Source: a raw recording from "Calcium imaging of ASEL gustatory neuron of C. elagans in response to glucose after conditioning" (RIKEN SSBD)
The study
Adult C. elegans expressing the FRET calcium indicator YC2.60 in the taste neuron ASEL were kept overnight on NaCl-free plates with 100 mM glucose (conditioned) or without (naive), then imaged in a microfluidic device while glucose at the nose was stepped. Groups: naive wild type, conditioned wild type, conditioned unc-13(e51), a mutant defective in synaptic transmission.

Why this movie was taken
It is one recording of the conditioned unc-13(e51) group, collected for comparison with the others; it was not chosen for what it shows. Three panels show the same head: CFP (left), YFP (middle, same grey scale, gamma 0.65) and YFP/CFP ratio (right; blue 2.1 or less, through cyan, green and yellow, to red 4.2 or more; a higher ratio means higher calcium; brightness follows total fluorescence). Colour at dim edges or in autofluorescent tissue is not a calcium readout. 241 frames, about 0.544 s apart, 0 to about 131 s; 0.4 µm per pixel. Glucose is 15 mM, then 0 mM from about frame 101 (54 s), then 15 mM from about frame 201 (109 s); switch frames are inferred from the protocol. Background-subtracted and smoothed; no motion, bleaching or bleed-through correction, so movement and focus also alter brightness.

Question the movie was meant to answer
Does the ASEL calcium signal change when glucose is removed or returned in a conditioned unc-13 mutant, and if so, when and in which direction?

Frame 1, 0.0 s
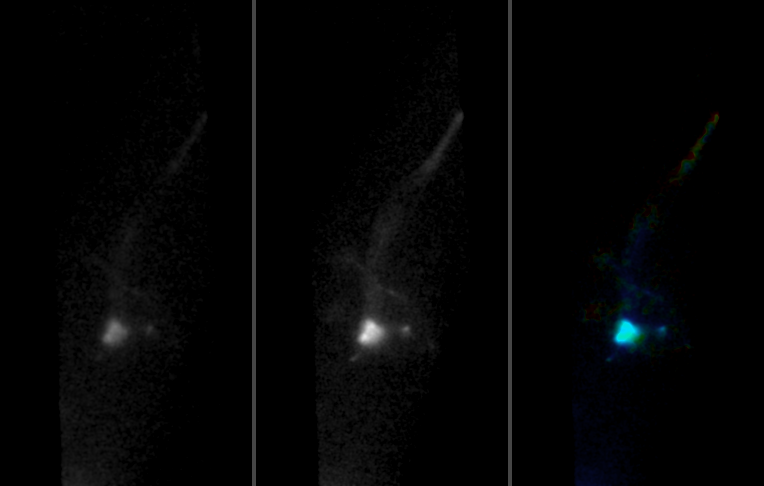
The neuron being filmed is ASEL, the left member of the ASE taste pair. Its soma lies near the nerve ring, one dendrite runs to a ciliated ending at the nose, and an axon enters the ring to contact interneurons. Here the dendrite is sharp near the nose but dim and blurred closer to the soma, probably because it leaves the focal plane. The thin process crossing just anterior to the soma is probably axon in the ring; the small spot beside the soma I cannot assign.

In other work ASEL is an ON cell, its calcium rising when NaCl increases. This experiment asks how it handles glucose after a night on glucose without salt. UNC-13 primes synaptic vesicles, so its loss severely reduces synaptic transmission. A response that survives would favour sensing within ASEL, although peptides or gap junctions could still contribute; a lost or altered one would implicate synaptic input.

At the start, with 15 mM glucose at the nose, ASEL appears to be at a low to moderate calcium level: YC2.60 in the soma gives a fairly even ratio in the lower third of the scale. One frame cannot show that this is a steady baseline. The dendrite is too dim for its mottled ratio to report calcium.

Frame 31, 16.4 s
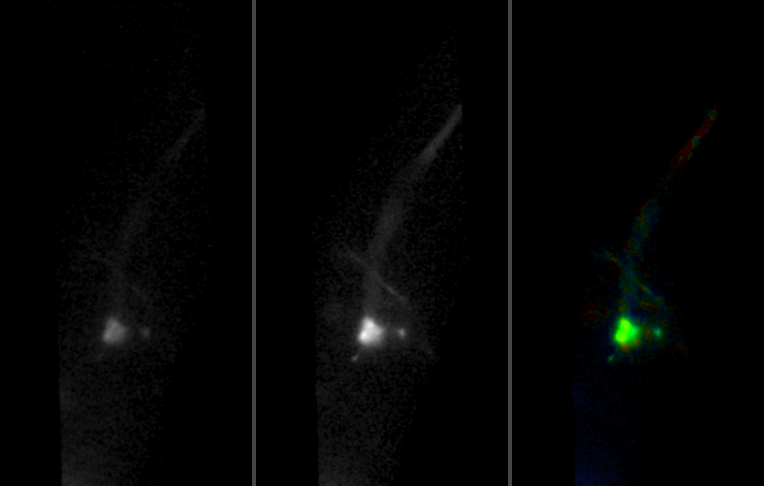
ASEL's calcium sinks to a very low level and then jumps, with no scheduled change in glucose. The soma's YC2.60 ratio falls steadily from just under a quarter of the scale at 0 s to almost the bottom at 4.4-4.9 s, then leaps to about 60% by 6.5 s. It climbs on to nearly 80% by 10-11 s, dips briefly near 13 s, peaks just above 80% at 14-15 s and is back near mid-scale by 16.4 s. During the jump, CFP in the soma drops by about a quarter while YFP brightens. That opposite behaviour indicates more FRET, since movement or defocus should affect both channels similarly.

The opening level was therefore not a steady baseline. Extrusion probably outpaced entry during the decline, until voltage-gated channels opened together. ASEL can fire all-or-none depolarisations that need the L-type channel EGL-19 (PMC6401061), and so abrupt a rise would suit one. Since this is an unc-13 mutant, the event probably does not need normal synaptic vesicle release, though peptides or gap junctions could contribute. A delayed response to flow or to the excitation light is also possible. Any response to glucose removal must now be distinguished from these swings.

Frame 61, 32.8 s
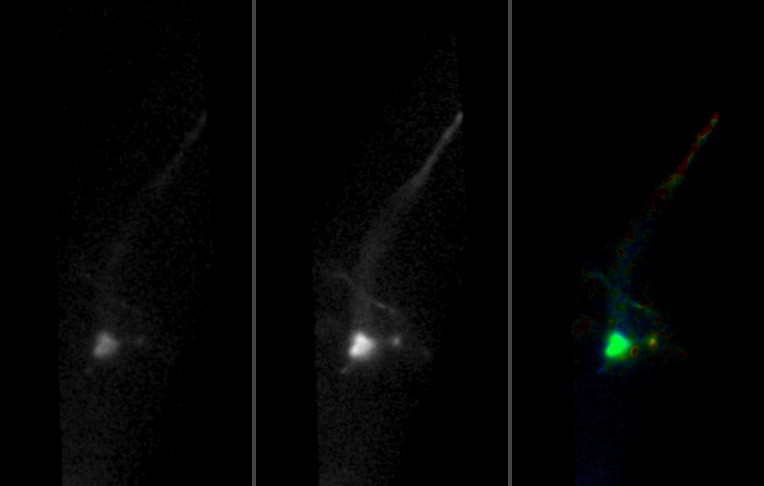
ASEL's calcium swings up a second time, to about the same height as the first, and then falls in steps while glucose should still be constant at 15 mM. The YC2.60 ratio in the soma bottoms just under mid-scale at 16.9 s, is back to about 70% by 18.6 s and stays between there and the low 80s until 24.6 s. It then drops to just under mid-scale by 27.3 s and about 30% at 28.4 s, rebounds to about 45% at 29.5 s, sinks to just under a quarter at 31.7 s and is up again to about 45% by 32.8 s.

Calcium entry probably stays balanced against extrusion for several seconds while the membrane is depolarised, then shuts off, with brief channel reopenings interrupting the clearance. A plateau-like depolarisation would fit, but voltage is not measured.

A second swing makes a one-off response to light or flow onset less likely, and favours repeated spontaneous activity that persists despite the unc-13 mutation. The soma drifts by roughly half its width or more from about 24 s, but CFP brightens while YFP dims during the fall, so lost FRET explains it better than movement.

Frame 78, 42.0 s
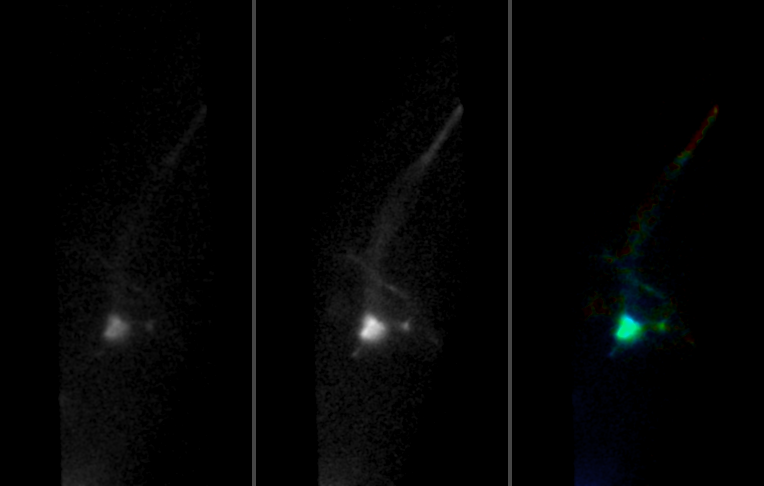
ASEL's calcium makes a short rise, falls to a trough and then rebounds quickly, with glucose still scheduled at 15 mM. The soma's YC2.60 ratio peaks at about 60% of the scale at 33.8 s, is back near mid-scale by 34.4 s, sinks through 36-37 s to the lower fifth at 38.8 s, returns to almost mid-scale by 40.4 s and partly relaxes by 42.0 s. The head shifts during this time, but the soma lies in nearly the same place at 38.8 and 42.0 s with clearly different ratios, so position alone does not explain the trough.

The fall takes about 5 s and the rise under 2 s. Extrusion and reduced entry probably outpace calcium influx on the way down, before channels reopen together.

The small spot beside the soma falls and recovers with it, suggesting it is part of ASEL or a coupled cell, though blurred soma light could contribute. A single dip or rise after glucose removal at 54 s would not be enough to call a response.

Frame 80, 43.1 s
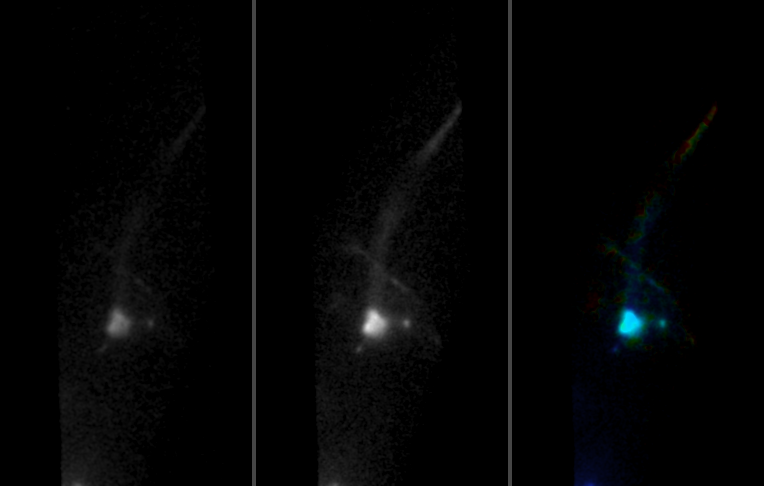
ASEL's calcium drops again within about 1 s, so the rebound at 40.4 s was brief rather than the start of another sustained rise. The soma's YC2.60 ratio falls in successive frames from a little over a third of the scale to about the lower quarter, near the 38.8 s trough. CFP in the soma brightens slightly while YFP changes little, as expected when FRET decreases. The head moves slightly, which could add to the uneven ratio across the soma at 42.6 s but probably does not explain the fall of the whole soma.

Calcium entry has probably shut off, leaving pumps and exchangers to clear the ion. YC2.60 binds calcium tightly and releases it slowly, so the true fall may be faster than the ratio shows.

The small spot beside the soma falls too, again fitting a part of ASEL or a coupled cell. Glucose should still be 15 mM, so ASEL can reach this low level without glucose removal.

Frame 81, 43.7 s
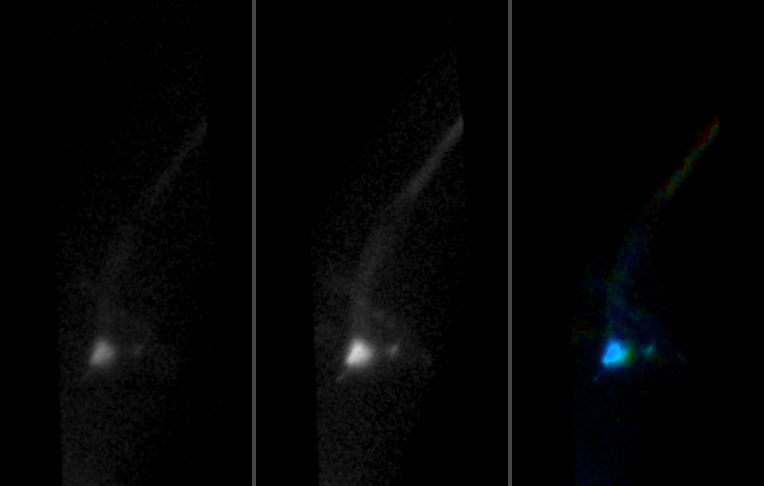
ASEL's calcium may still be falling, but this step is less secure than the last because the head moves sharply. The YC2.60 ratio at the soma's centre slips from about the lower quarter of the scale to slightly below it, as expected if calcium entry stays shut and pumps keep clearing the ion. However, the soma moves back from the nose by more than its own width, and its ratio is now lopsided, higher on the side facing the small spot and lower on the other. CFP and YFP are recorded simultaneously, so movement itself should not separate them. A small registration error that depends on where the soma lies in the field would tilt the ratio this way, so the rim is probably not a local calcium rise. The small spot is smeared and does not clearly fall with the soma.

The crossing ring process nearly vanishes, probably because the head also rolls or tilts out of focus. Severe unc-13 mutants move poorly but are not completely immobile, so weak muscle contraction could be responsible; fluid pressure in the device could also push the head. Glucose should still be 15 mM.

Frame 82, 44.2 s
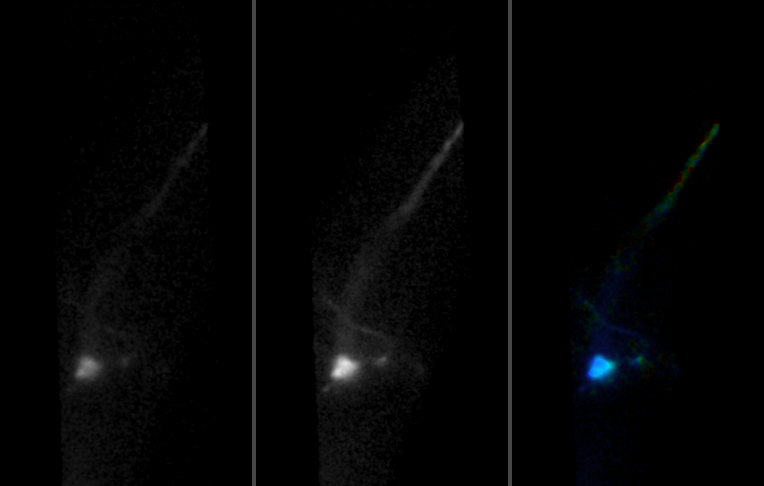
ASEL's calcium has stopped falling clearly and stays low. The YC2.60 ratio at the soma's centre remains at roughly the lower fifth of the scale or just under, with no step larger than the variation across the cell. Calcium entry is probably still small and roughly balanced by extrusion, although slow calcium release from YC2.60 could hide a brief change.

The soma remains slightly higher in ratio on the side facing the small spot and lower on the other. The tilt persists at the new position, which fits a small registration error there better than a brief local calcium entry. The head is still moving: the soma shifts further from the nose, by about its own width, and the crossing ring process comes back into view, probably as the head rolls or tilts back towards focus. The small spot is too dim and uneven to read separately.

Glucose should remain at 15 mM for about another 10 s, so this low level precedes its removal.

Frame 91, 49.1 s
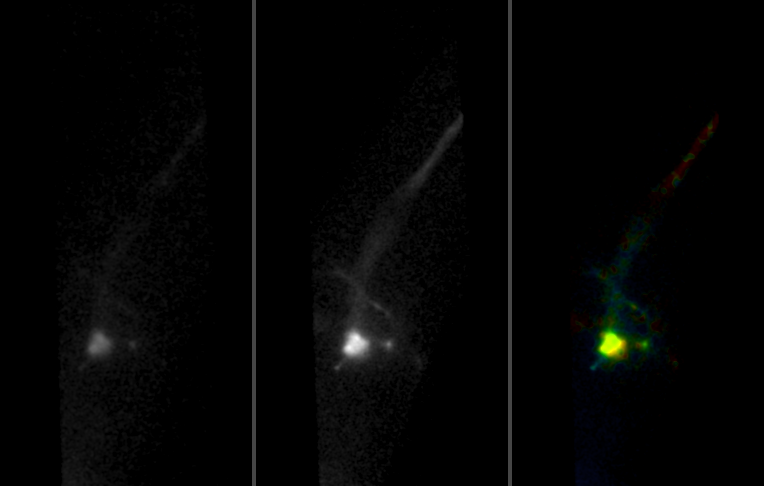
ASEL fires another steep calcium swing, almost as abrupt as the jump near 5 s and about 5-10 s before glucose is due to be removed. From just under the lower fifth of the scale at 44.2 s, the soma's YC2.60 ratio passes a third by 44.8 s and nearly two-thirds by 45.8 s, then climbs more slowly to just above 80% at 47-48 s. CFP dims clearly while YFP brightens and the soma hardly moves up to 47.5 s, so this is a real FRET increase. Voltage-gated calcium channels probably opened together on depolarisation, with entry then slowing as extrusion caught up.

By 49.1 s the ratio is lower and more even, still above mid-scale. Calcium is probably falling, but the soma also moves towards the nose by about its own width, so the size of the drop is less certain. The stronger signal on the small-spot side at the peak may be misalignment. The small spot rises and falls with the soma, again fitting part of ASEL or a coupled cell.

A fall continuing past 54 s could simply be this swing ending.

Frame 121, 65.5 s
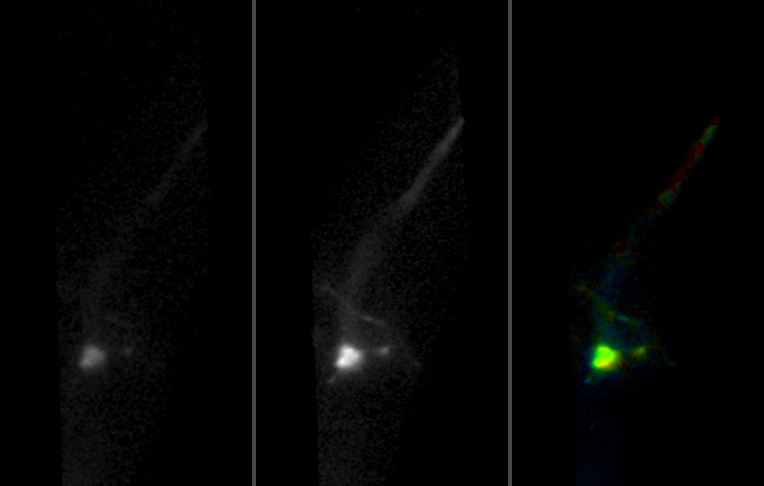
ASEL's calcium turns sharply upward at the moment glucose is due to be removed, and reaches its highest level so far. Calcium was falling beforehand: the soma's YC2.60 ratio drops from about 70% of the scale at 49.1 s to about 15% at 54.0 s. Removal therefore did not start that fall. The rise begins between 54.6 and 55.1 s, within about a frame of the inferred switch; the ratio reaches the upper quarter by 56.8 s and about 90% at 61-63 s, then drops to just above 60% by 65.5 s with glucose still absent.

CFP dims during the rise while YFP brightens, so this is real FRET; the uneven small-spot side is probably misalignment.

Glucose removal probably depolarises ASEL and opens voltage-gated calcium channels, an OFF-type response that does not need UNC-13. In four of five other recordings compared from this dataset, two of them conditioned unc-13 animals, ASEL also starts rising within a frame or so of this time, which favours removal as the trigger. But this ASEL rose just as steeply near 45 s, and more so near 5 s, without a switch, so another spontaneous swing cannot be excluded from this trace alone.

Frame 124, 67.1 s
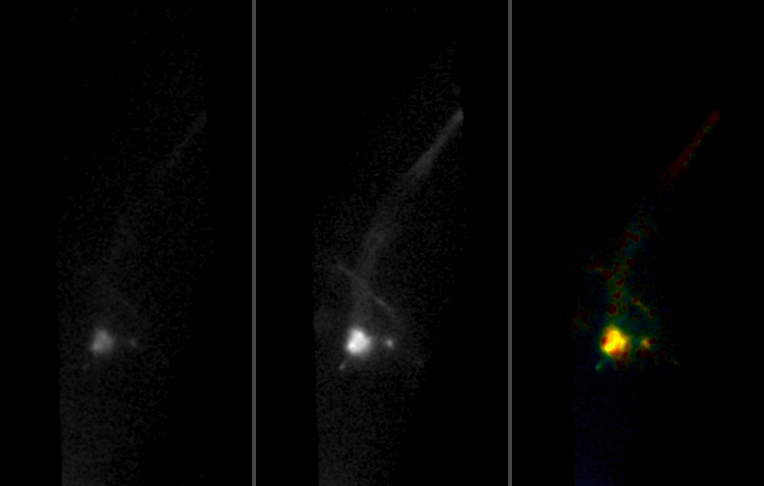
ASEL's calcium rises again within about 1.6 s, with glucose still absent, so the low point at 65.5 s was a partial dip rather than the end of its high-calcium period. The soma's YC2.60 ratio climbs in successive frames from just above 60% of the scale to roughly the upper quarter, with smaller gains toward 67.1 s. CFP dims while YFP stays about as bright, so FRET has probably increased. The soma drifts toward the nose by less than its width, and the high patches at its edges by 67.1 s lie where light is dim, so they are probably not local calcium entry. The small spot also appears to rise.

Voltage-gated calcium channels have probably reopened before extrusion finished clearing the ion. Sustained drive from glucose removal could produce this second rise, but ASEL also made repeated swings at constant glucose, so the rise alone does not separate a response from spontaneous activity.

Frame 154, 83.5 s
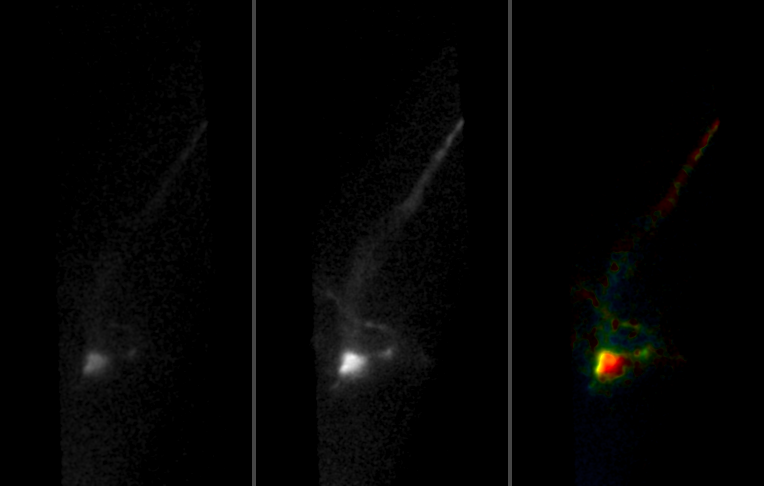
ASEL now holds its calcium high instead of swinging back down, with glucose still absent. The soma's YC2.60 ratio stays around the upper quarter of the scale from 67.1 to 80.8 s, with only small ups and downs, while CFP remains dim beside bright YFP. Apart from the partial dip at 65.5 s, the high state has lasted about 27 s and is steadier than anything before removal. It is not yet far longer: at constant glucose, two swings joined by a dip to mid-scale kept calcium up for about 21 s, from 6 to 27 s. This modestly strengthens the case for an OFF-type response that outlasts the switch and does not need UNC-13, though a change in spontaneous activity remains possible. Persistent depolarisation probably keeps calcium entry balanced against extrusion.

By 83.5 s the ratio nears the top on the soma's small-spot side, but the soma has moved away from the nose and its opposite edge is lower, so misalignment may explain much of this apparent rise.

The ring process now curves toward the small spot, which appears linked to the soma. That supports the spot being a bend in ASEL's axon.

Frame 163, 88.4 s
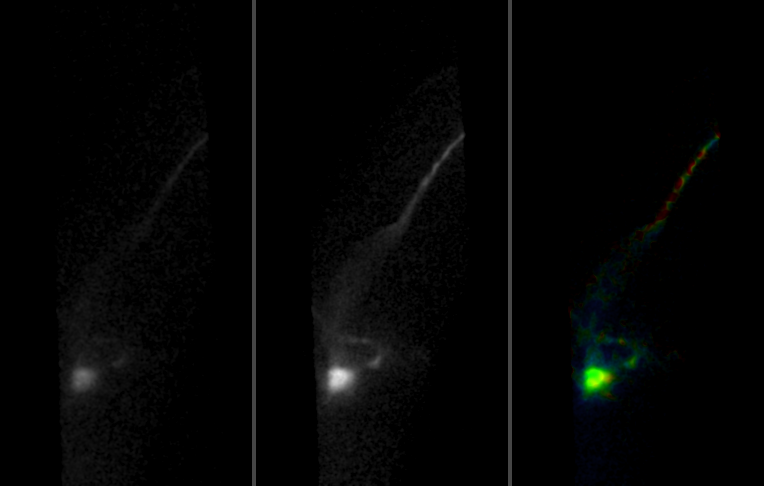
ASEL leaves its prolonged high-calcium state about 30 s after glucose removal, although glucose is still absent. The soma's YC2.60 ratio falls from near the top of the scale at 83.5 s to below the upper quarter by 85.2 s and about mid-scale at 86.2 s, then bottoms slightly lower at 86.8-87.3 s. Most of the soma changes together and barely moves between 85.2 and 86.8 s, so the fall is probably a real loss of FRET.

Calcium entry has probably decreased as ASEL repolarised or its channels inactivated, letting extrusion win. If removal drove the high state, its effect has faded or adapted; the end of a long spontaneous plateau fits equally well. Calcium remains above its pre-removal troughs, and by 88.4 s the ratio is slightly above mid-scale, though the higher edge facing the small spot may be misalignment.

The ring process now bends back continuously into the small spot, strengthening its identification as part of ASEL's axon.

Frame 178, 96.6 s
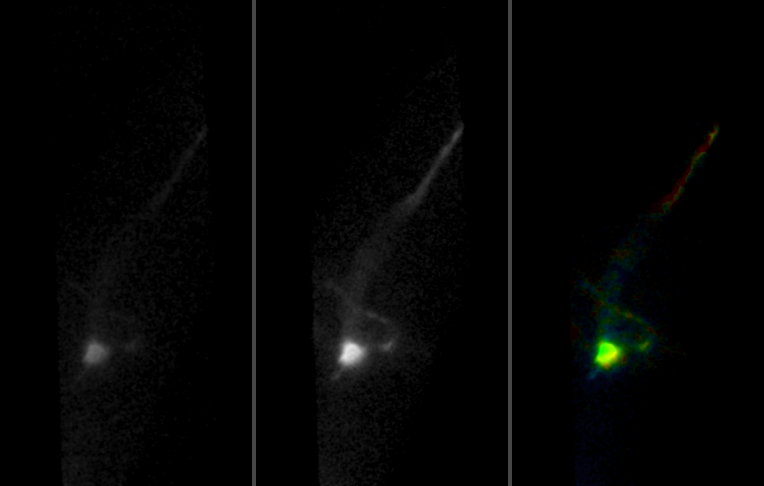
ASEL's calcium swings back up while glucose is still absent, so the fall at 85-87 s was a dip, not a lasting exit from the high state; my suggestion that a removal effect had faded was premature. The soma's YC2.60 ratio climbs from just above mid-scale at 88.4 s to near the top by 91.2 s, eases to about the upper quarter at 92.8 s, partly recovers at 93.9 s, then falls to slightly above mid-scale by 96.6 s. CFP dims at the high points and brightens at the low ones while YFP stays bright, indicating real FRET changes. The axon bend also rises at 91.2 and 93.9 s, though it is dim.

Voltage-gated channels are probably reopening repeatedly before extrusion clears the calcium. Even the dips stay above the pre-removal troughs, which fits sustained drive after glucose removal that does not need UNC-13, but spontaneous activity could also have shifted upward. The soma moves toward the nose by about its own width by 96.6 s, making the size of the last drop less certain.

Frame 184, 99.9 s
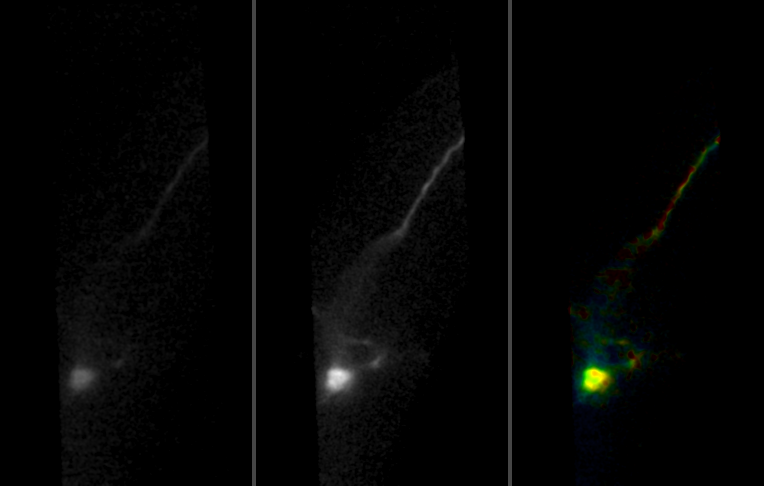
ASEL's calcium dips to about mid-scale and then climbs again, still without glucose, so the drop seen at 96.6 s was real and continued. The soma's YC2.60 ratio sinks to its low at 97.7-98.2 s, edges up by 98.8 s, then rises faster to roughly the upper quarter by 99.9 s. The soma lies in nearly the same place at 96.6 and 98.8 s with a lower ratio at the later time, so position alone does not explain the dip.

The rise is less secure in size: the soma moves away from the nose by more than its width between 98.8 and 99.9 s, and the dendrite sharpens, suggesting that the head also rolls. CFP dims more than YFP, which still favours increased FRET; the patchy soma edge is probably misalignment.

Voltage-gated channels have probably reopened before extrusion finished. This low matches the one near 87 s and stays above the pre-removal troughs, fitting a raised calcium floor. Such swings make any change at glucose return, about 9 s away, hard to attribute.

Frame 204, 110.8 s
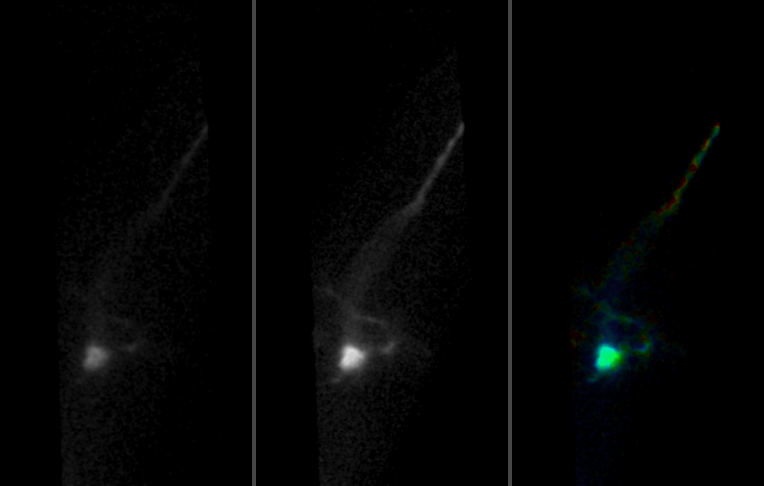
ASEL's calcium makes one more high swing without glucose, then falls sharply around glucose return. The soma's YC2.60 ratio climbs into the upper quarter of the scale at 101.5-103.7 s, dips by 105.3 s and partly recovers at 107.0 s, then drops to just under mid-scale by 109.2 s and to about 35% of the scale by 110.8 s. The soma barely moves between 107.0 and 109.2 s, CFP brightens while YFP dims slightly, and the axon bend falls too, so the loss of FRET is real. The patchy high edges at 103.7 s are probably misalignment.

Calcium entry has probably shut off, leaving extrusion to win. Glucose return could hyperpolarise ASEL, mirroring an OFF-type rise, but the steep fall begins about 1 s before the inferred 109 s switch. Either the true switch comes slightly earlier or a spontaneous swing started the fall. This is the lowest level seen since the rise after removal, breaking the raised floor, though still above the troughs near 39, 44 and 54 s. Whether it stays low is the better test.

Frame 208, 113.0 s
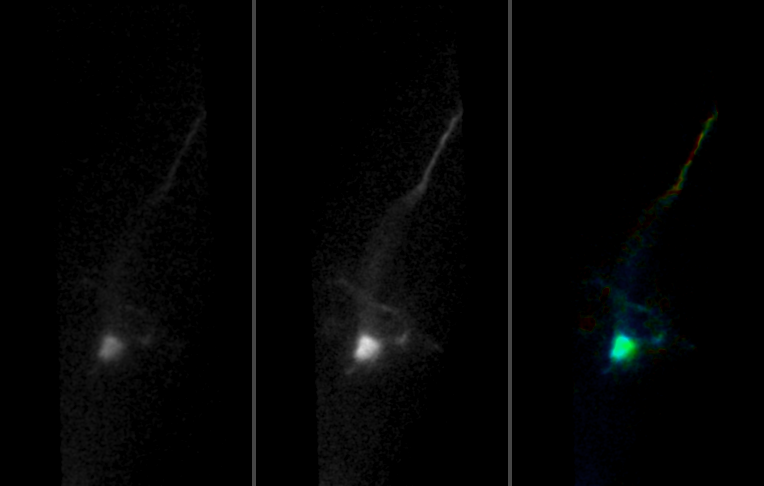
ASEL's calcium makes a small, brief rebound about 2 s after glucose return, then slips back, so the low level at 110.8 s was not yet a settled floor. The soma's YC2.60 ratio rises from about 35% of the scale to about 45% by 111.3 s, stays near there at 111.9 s, then eases to about a third by 113.0 s. CFP changes little while YFP briefly brightens, and the axon bend appears to follow, so this is probably a small real FRET change. The soma drifts toward the nose by less than its own width, so the higher side facing the bend at 113.0 s is not secure evidence of local calcium entry.

Voltage-gated channels probably reopened briefly before extrusion won again. Rebounds from dips without glucose reached the upper quarter, so this weak one fits reduced drive after glucose return. However, ASEL made a similarly brief rebound near 40 s at constant glucose, so spontaneous activity can still explain it.

